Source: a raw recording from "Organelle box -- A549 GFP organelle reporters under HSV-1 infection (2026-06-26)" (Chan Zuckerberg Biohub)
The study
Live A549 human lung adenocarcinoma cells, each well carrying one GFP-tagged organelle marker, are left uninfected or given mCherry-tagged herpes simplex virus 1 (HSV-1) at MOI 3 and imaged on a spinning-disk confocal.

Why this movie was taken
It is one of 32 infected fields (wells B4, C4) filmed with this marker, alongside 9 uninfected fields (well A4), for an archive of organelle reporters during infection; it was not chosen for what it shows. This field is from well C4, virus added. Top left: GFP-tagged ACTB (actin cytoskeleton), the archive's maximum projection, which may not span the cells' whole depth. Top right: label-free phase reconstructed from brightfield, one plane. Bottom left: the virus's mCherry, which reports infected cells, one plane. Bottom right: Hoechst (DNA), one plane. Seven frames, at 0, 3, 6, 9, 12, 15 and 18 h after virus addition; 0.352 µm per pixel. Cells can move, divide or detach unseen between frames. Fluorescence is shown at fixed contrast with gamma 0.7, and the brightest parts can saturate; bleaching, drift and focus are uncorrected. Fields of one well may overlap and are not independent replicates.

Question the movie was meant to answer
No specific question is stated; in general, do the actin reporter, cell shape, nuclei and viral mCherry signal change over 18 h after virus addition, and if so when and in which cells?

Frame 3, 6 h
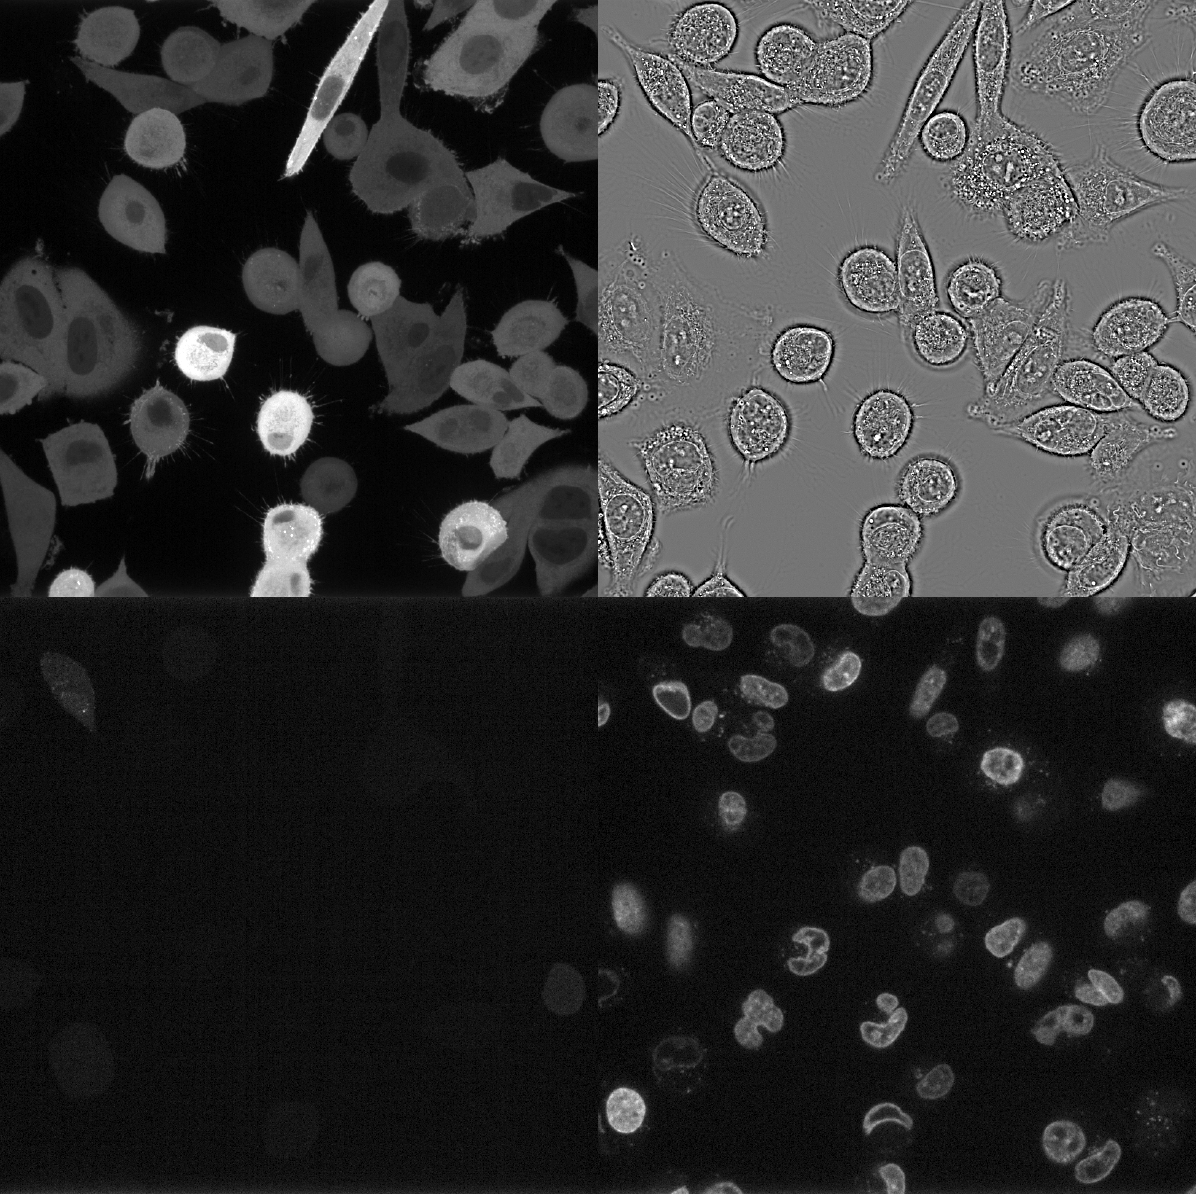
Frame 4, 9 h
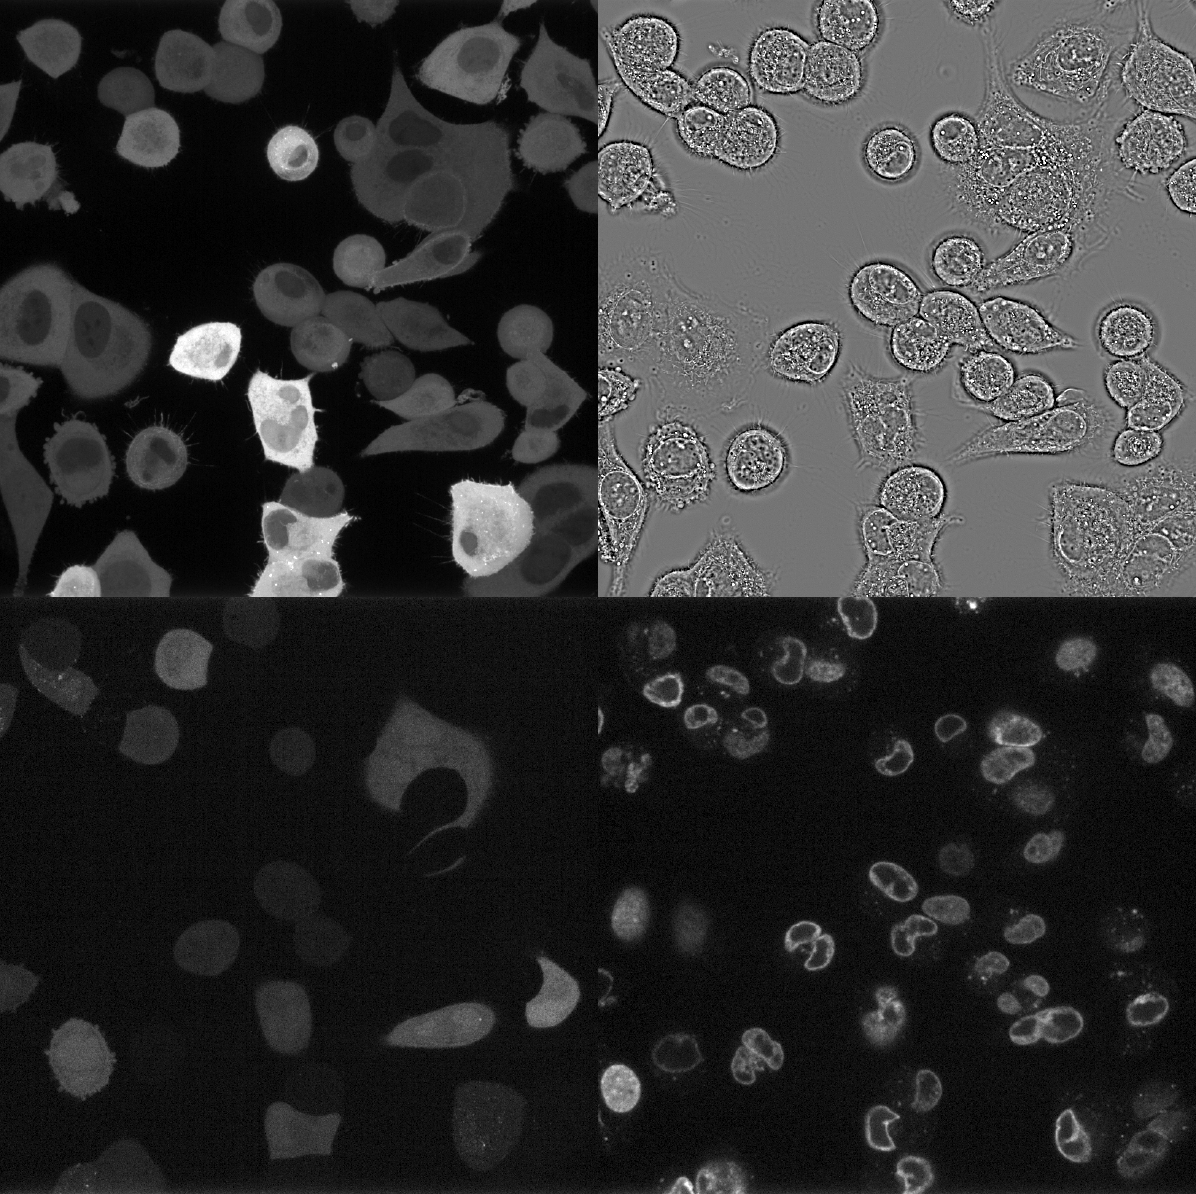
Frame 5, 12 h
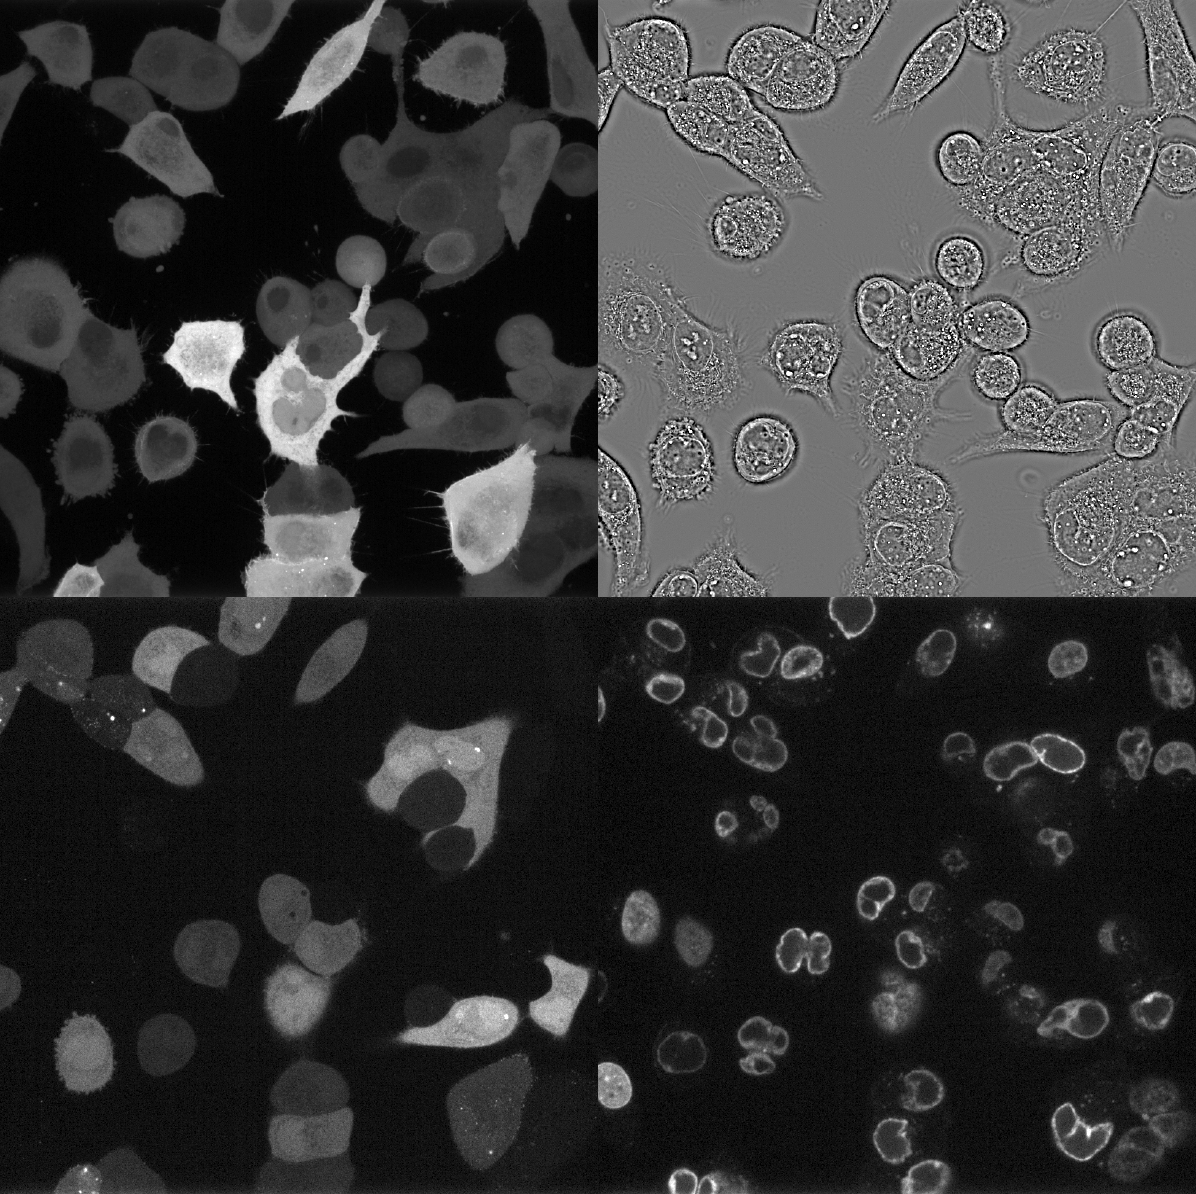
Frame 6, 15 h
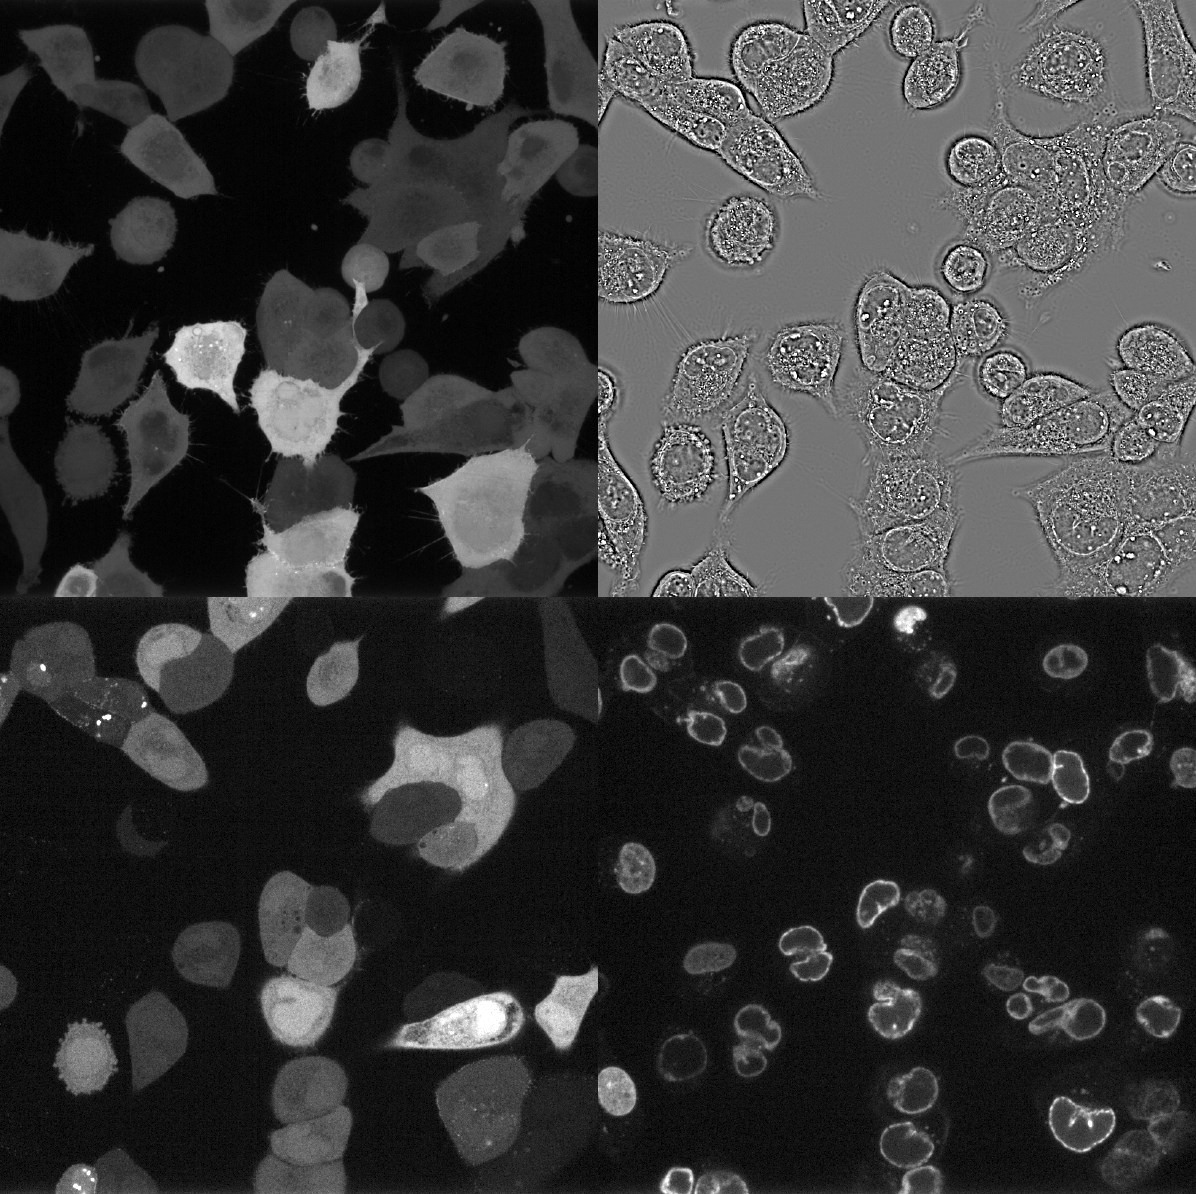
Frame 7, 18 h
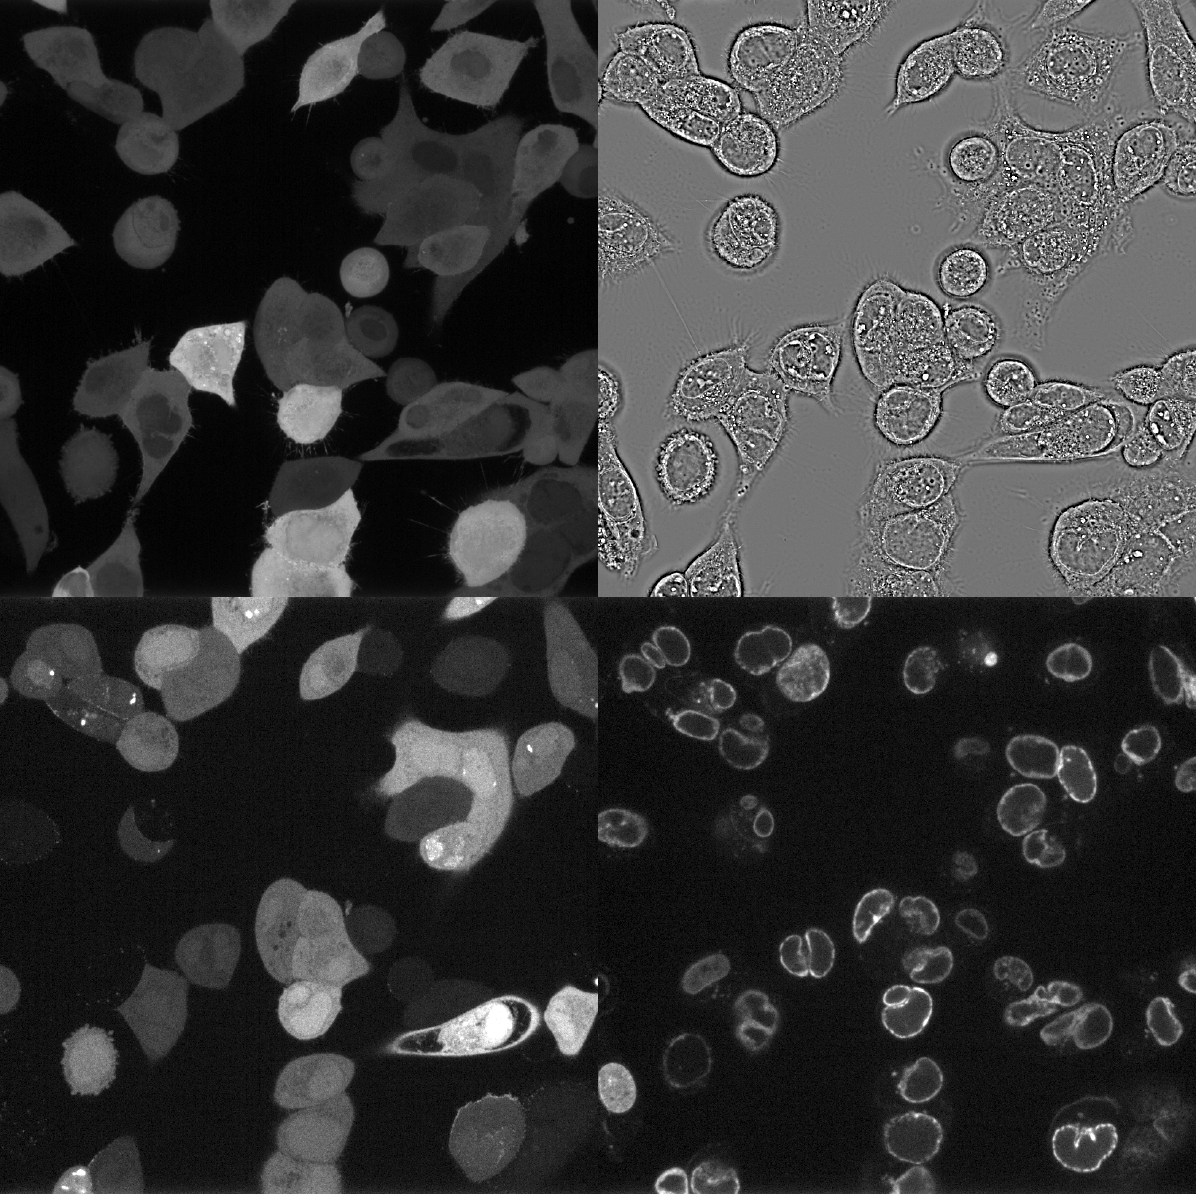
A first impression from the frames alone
GFP-ACTB loses its nuclear exclusion, and this persists in cells that have re-spread. Seen: nuclei are clear dark shapes in GFP-ACTB at 0-3 h. By 12-18 h many match the cytoplasm, some with only a thin brighter outline. The notes record the median nuclear-to-cytoplasmic signal rising from about 0.5 to 0.86, against 0.5-0.6 in two uninfected fields. The new point is that the large bright cell is broad and angular at 15 h, yet its nucleus almost disappears into the cytoplasm, so rounding alone is a weaker explanation. Inference: actin import may rise, export may fall, the nuclear envelope or pores may leak, or replication compartments may change nuclear volume and accessibility. Thicker cytoplasm above the nucleus in the maximum projection remains a serious alternative.

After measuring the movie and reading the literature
Actin's dark nucleus: probably hidden, not filled
In herpes-infected lung cells the nucleus usually stops showing as a dark hole in the flattened actin image, probably mainly because the cells become thicker, although real actin entry into some nuclei late in infection cannot be ruled out.

The test that would decide this, actin signal in one section through the middle of each nucleus, cannot be run here: only a maximum projection is available, and cell height was not measured.

What is seen. In uninfected A549 cells GFP-actin usually leaves the nucleus as a dark hole. After HSV-1 the hole usually fades. Nuclei with a nuclear/perinuclear ratio above 0.85 go from 4 of 100 at 0 h to 68 of 109 at 6 h and 68 of 112 at 18 h, over four fields in two wells; in two uninfected fields they go from 12 of 35 to 6 of 52. The control is one well, so virus and well are not fully separated.

The fading usually persists but not always. Of 126 three-hour steps that start high and end mCherry-positive, 13 drop below 0.75, and at 18 h 17 of 93 mCherry-positive nuclei are still below 0.70. One B4_7 cell regains a clear dark nucleus as its mCherry nearly triples. A general, irreversible breach is therefore unlikely.

Why thickness is favoured. Cytoplasm above or below the nucleus sets the projected value in a thick cell. The rise comes at 3-6 h, mostly before mCherry. In 158 mCherry-off nuclei then, the ratio is 0.54 at weak and 0.92 at strong phase edges. In the cells the first reader named, at 6-12 h, only part of the Hoechst nucleus is dark, with a sharp edge, unlike even filling. When nuclei turn dark again, phase contrast falls in 8 of 8 measurable steps. The first reader took an angular outline as evidence against rounding; a B4_7 cell is angular at 3 h with a ratio near 0.9 and no mCherry.

What speaks against it. Partial dark patches occur in only 15 of 68 high nuclei at 6 h and 4 of 68 at 18 h, whereas evenly filled nuclei reach 38 of 112 at 18 h against 2 of 52 uninfected. A residual of +0.04 to +0.18 remains late after matching, and +0.21 at 6-9 h in one field. Phase contrast predicts the ratio only weakly in uninfected cells and at 6-18 h, and upward steps show no consistent contrast gain.

So projection could have produced the finding and probably explains the early rise; for late nuclei, real entry in a subset stays open, its mechanism untested. Published pore dilation at 12-16 h makes it conceivable. The nearest work opened concerns nuclear actin filaments, not bulk actin. The archive's full GFP stacks could settle it in these same cells.

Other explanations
1. Real late nuclear entry of GFP-ACTB (import, export or leak) in a subset, about 22%. For: 38 of 112 nuclei evenly filled at 18 h; large cell even at 15 h (p10 0.86) at its 3 h area; late residual; lower cell 12->15 h, ring GFP 0.74->0.60 as N/C rises 0.63->0.94, with GFP-Hoechst rho -0.47. Against: that anticorrelation is not specific (29% of uninfected nuclei are below -0.3; infected 15-18 h median is +0.12); both cells look thicker in phase at 15 h (by eye). Import, export and leak cannot be told apart.
2. General irreversible loss of the nuclear barrier, about 3%. Against: 17 of 93 mCherry-positive nuclei still below 0.70 at 18 h, and 13 of 126 steps reverse. Hoechst rims look continuous, weak evidence.
3. Nuclear size change: contributor. Main median area 1500->1235->1671 px (0, 9, 18 h), so swelling does not explain the early rise but could add later.
4. Bleaching, saturation, gamma: not sufficient; gamma undone, saturation low when N/C is high in the three measured cells after 6 h, uninfected fields on the same schedule do not rise.
5. mCherry bleed-through: unlikely as main cause; the rise precedes mCherry.
6. Overlapping cells: contribute scatter.

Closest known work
Nearest opened: PMC4999551 (passages). HSV-1 at MOI 3 in fibroblasts with LifeAct-GFP-NLS, single Z-sections: mostly diffuse nuclear signal at 8 and 18 hpi (94%, 87%); fractionation after HCMV found no detectable rise in nuclear beta-actin. Same: HSV-1, MOI 3, nuclear actin. Differs: probe forced into the nucleus, filaments rather than bulk GFP-ACTB, fractionation for HCMV only. What is left as new is only the possible late bulk entry, unproven.
PMC5850386 (passages): review; nuclear actin filaments in alphaherpesvirus infection are disputed. Differs: not bulk nuclear/cytoplasmic ratio.
PMC6584977 (passages): HSV-1 dilates nuclear pores in Vero cells, images at 12 and 16 hpi, Us3-dependent. Makes a late leak conceivable; differs: EM, no actin or soluble reporter.
PMC6053530 (passages): spread against roundish cells and GFP entry by FRAP; predicts faster import in spread cells. Differs: uninfected MSCs, no actin.
Not opened, abstracts only: PMC6694222 (importin-9/exportin-6 shuttle actin), PMC3185702 (actin in herpesvirus infection), PMC6832731 (HSV-1 chromatin margination).

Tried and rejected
First segmentation gave no output, rewritten. Footprint area was unreliable: watershed splits clumps and multinucleate cells. mCherry as a leak reporter was dropped: its plane ratio is already >1 in nuclei of the named infected cells (1.3-2.2 at 9-15 h, usable masks). The bright-rim test was not decisive. Within-frame N/C against nuclear mCherry was negative at 9-12 h (-0.37, -0.33) and flat later; change in N/C against change in mCherry was -0.18, n=283. The first version leaned on reversals and partial patches without denominators; counted, both are minorities, so the claim was narrowed.

